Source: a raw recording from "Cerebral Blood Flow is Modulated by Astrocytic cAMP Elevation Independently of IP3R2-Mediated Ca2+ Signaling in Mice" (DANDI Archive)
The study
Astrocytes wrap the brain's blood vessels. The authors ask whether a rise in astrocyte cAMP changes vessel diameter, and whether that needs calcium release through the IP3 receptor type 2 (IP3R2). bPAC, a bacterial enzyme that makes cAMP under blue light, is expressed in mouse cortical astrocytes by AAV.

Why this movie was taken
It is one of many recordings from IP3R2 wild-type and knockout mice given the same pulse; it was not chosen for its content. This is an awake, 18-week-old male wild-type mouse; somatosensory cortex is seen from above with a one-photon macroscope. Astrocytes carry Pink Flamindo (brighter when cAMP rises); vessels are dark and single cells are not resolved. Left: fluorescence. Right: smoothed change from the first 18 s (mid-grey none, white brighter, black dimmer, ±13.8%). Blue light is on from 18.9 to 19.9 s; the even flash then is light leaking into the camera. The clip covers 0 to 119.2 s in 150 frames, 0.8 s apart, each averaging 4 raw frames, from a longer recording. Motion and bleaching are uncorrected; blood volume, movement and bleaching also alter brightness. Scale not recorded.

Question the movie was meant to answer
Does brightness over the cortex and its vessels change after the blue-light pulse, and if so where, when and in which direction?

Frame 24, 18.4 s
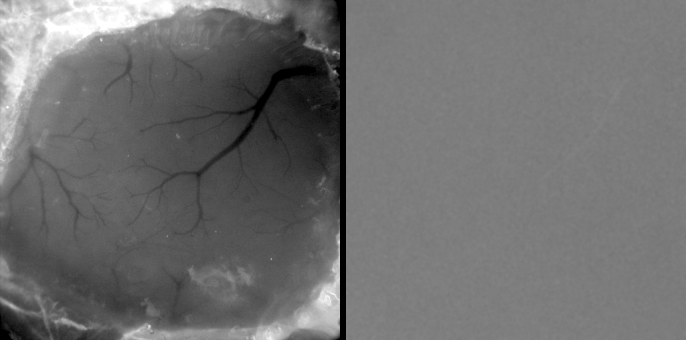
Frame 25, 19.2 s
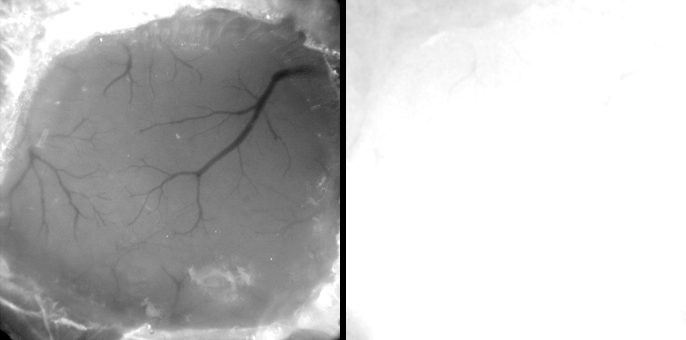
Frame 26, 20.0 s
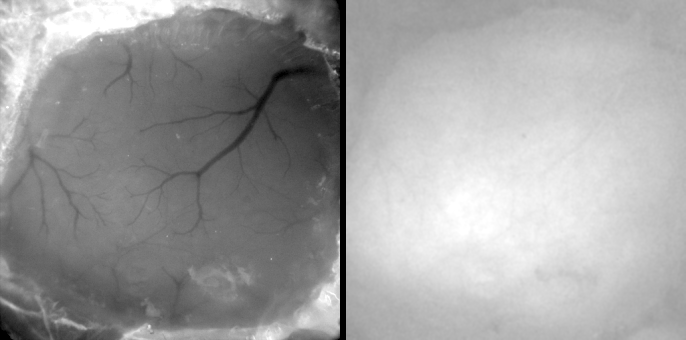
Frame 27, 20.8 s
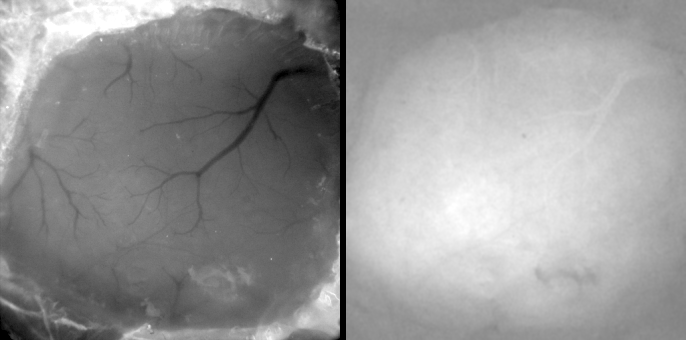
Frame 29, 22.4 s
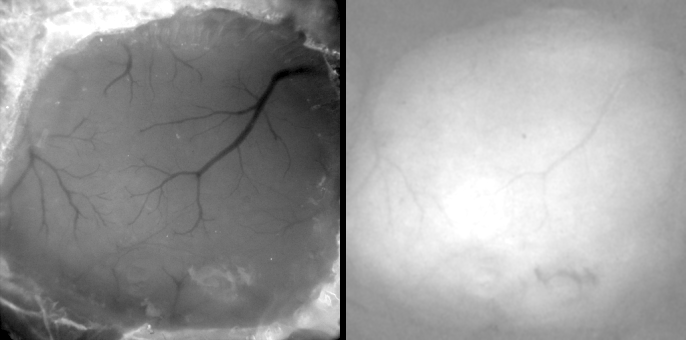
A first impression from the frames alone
Vessels change in two directions within about 4 s of the pulse, and tissue dips with the dark phase. Seen: the upper trunk and branches are brighter than nearby tissue at 20.8 s. By 22.4 s the left tree and lower fork are dark lines, and the trunk is darkest at 23.2 s. By 27.2 s the vessels blend in again although tissue is as bright as ever. The saturated core of the focus is also smaller at 23.2 s than at 22.4 or 27.2 s, so tissue dims while vessels darken. Inference: a brief rise in absorbing blood in both compartments fits this better than vessels simply lacking sensor, because that contrast should last as long as the tissue signal. Established: blue light alone can dilate arterioles in naive mice (PMC5290324), and a flash can arouse the animal. The resting swing at 0.0 s is a warning that the bright phase could be coincidence. The notes give the trunk a contrast gain of 10 to 18% with at most about 2% widening, so dilation is not shown.

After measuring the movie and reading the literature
Flash makes one mouse's brain vessels brighten, then darken
Within four seconds of a blue flash on the cortex of one awake mouse, in both of its recordings, surface vessels lost contrast with the surrounding tissue (the large trunk becoming briefly brighter) and then became darker; four of five mice showed a similar drop from brighter to darker, and the cause, perhaps the animal's reaction to the light, was not tested.

What would decide the cause was not available: no bPAC-free movie, no haemoglobin channel, no behaviour record, one pulse per movie. What follows is therefore a description with an inferred cause.

In this mouse, in 2 of 2 recordings, surface vessels fall quickly in brightness between 1 and 4 s after the pulse. In the main movie the trunk and top vessels are first about 0.6-0.7% above their pre-pulse contrast; the left tree is not, and the fork is barely so. The left tree then darkens at frames 28-29 and the fork and trunk at frame 30, by 0.6-1.2% against the later level. For one frame the left tree is dark while the upper trunk is bright, again in 2 of 2 recordings. One lamp, gain or uniform-tissue change cannot do that, shifts are under 0.1 px, and specks change far less than vessels. Trunk falls of this size occur in 2.5% and 1.7% of other windows.

Two parts of the first report fail. The tissue dip is within frame-to-frame noise, and the shrinking core is display clipping. 'Both compartments' is unsupported because arteries and veins are not identified. Its caution about dilation is right: depth rises without consistent widening.

Generalising is weak. A fall from frame 27 to frames 29-31 appears in 4 of 5 mice, including both knockouts, but not WT 270; across mice p is 0.058, and 0.093 once the lasting tissue-linked gain is removed. Frame 27 exceeds the pre-pulse level in 3 of 5 mice with mean about zero. WT 316 looks like a delayed step rather than a two-way change. My p of about 1e-4 is conditional on these five mice.

The favoured cause, at about 0.45, is the awake animal's reaction to the flash. Spontaneous bright transients in this mouse dip below their baseline afterwards in 8 of 9 cases, though less deeply than after the pulse. The nearest paper opened, PMC10487464, reports that opsin-free awake mice respond to a blue cortical LED as much as opsin mice and attributes this to vision and startle. PMC11931294 describes an early haemoglobin fall in large veins at locomotion. A delayed sensor-contrast step, aliased pulse or breathing, direct light action and cAMP itself remain possible.

Averaging four frames at 5 Hz could alias heartbeat or breathing into part of this, and cannot be checked in the decoded video. The source paper was not openly readable. The practical value is a caution: vessel contrast in the first four seconds needs a light-only control before it is credited to astrocyte cAMP.

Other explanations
1. Delayed sustained contrast gain (tissue signal rising while blood lacks sensor) plus noise, about 0.20. For: WT 316 looks like a delayed step (frame 27 -0.38, then about -1.2 and it stays); removing a fitted tissue gain weakens the group result (p 0.093). Against: in this mouse the fall recovers by frames 33-35 while tissue stays bright.
2. Resting oscillation of 3-5 s, or aliased pulse/breathing, at a chance phase, about 0.12. For: such rhythms are present; 2-3% of windows match in one movie. Against: same order in both recordings and same sign in 4 of 5 mice.
3. Astrocyte cAMP acting on vessels without IP3R2, about 0.10. For: present in both knockouts. Against: none specific; begins within about 1 s of light off, and untested without bPAC.
4. Direct blue-light or heat effect on arterioles (PMC5290324), about 0.08. For: reported in naive mice. Against: no consistent widening here; power unknown.
5. Movement or defocus, about 0.05. For: shifts to 0.08 px, specks correlate with vessels (0.5-0.8 across movies). Against: opposite signs in one frame; specks change 0.02 against 0.17.

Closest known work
Nearest, opened: PMC10487464. Same: awake mouse, thinned skull, macroscope, blue LED on somatosensory cortex, early vascular response; opsin-free controls respond alike (17.9% vs 14.5% maximum diameter), attributed to visual sensing and startle. Differs: 3 s LED, labelled plasma, arteriole diameter. Left as new: a sub-4-s fall from brighter to darker vessel contrast with left tree before trunk, in one mouse.
PMC11931294 (opened): locomotion gives an early haemoglobin fall in large draining veins, later a rise. Differs: locomotion, spectroscopy; vessels here are not typed.
PMC5290324 (opened): blue light dilates arterioles in naive mice, veins unchanged. Differs: optical fibre, dilation.
PMC4468581 (opened): blue light on astrocyte ChR2, flow onset 0.7 s, anaesthetised. Differs: channel, speckle flow.
PMC5544736 (abstract only): the sensor.

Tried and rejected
Measurements against the finding: tissue dip is noise-sized; left tree has no bright phase; frame 27 is not above pre-pulse level across mice (3 of 5, mean -0.04) or in the repeat's pooled vessels; WT 270 goes the other way (-0.26); mouse-level p = 0.058, or 0.093 after gain removal; separate undershoot is not a group effect (p 0.74; p 0.26); no consistent widening; single-movie rank 97th percentile only, KO 276 92nd; pulse trough deeper than spontaneous ones, against simple identity with them. A pooled vessel mask partly hid the event. Region bendUR was empty and dropped.
Data handling: the 4-frame average (0.8 s) of 5 Hz data cannot show order finer than 0.8 s and may alias heartbeat or breathing into slow, phase-shifted swings; this could add to the event and cannot be tested here. Frame 26 may mix in leaked light, so it is not used. The right panel's clipping produced the apparent core change. 8-bit gamma video limits precision. The clip is an excerpt with one pulse. One-photon projection mixes depths, so artery, vein and tissue contributions are not separable. Repeated frames were not found.

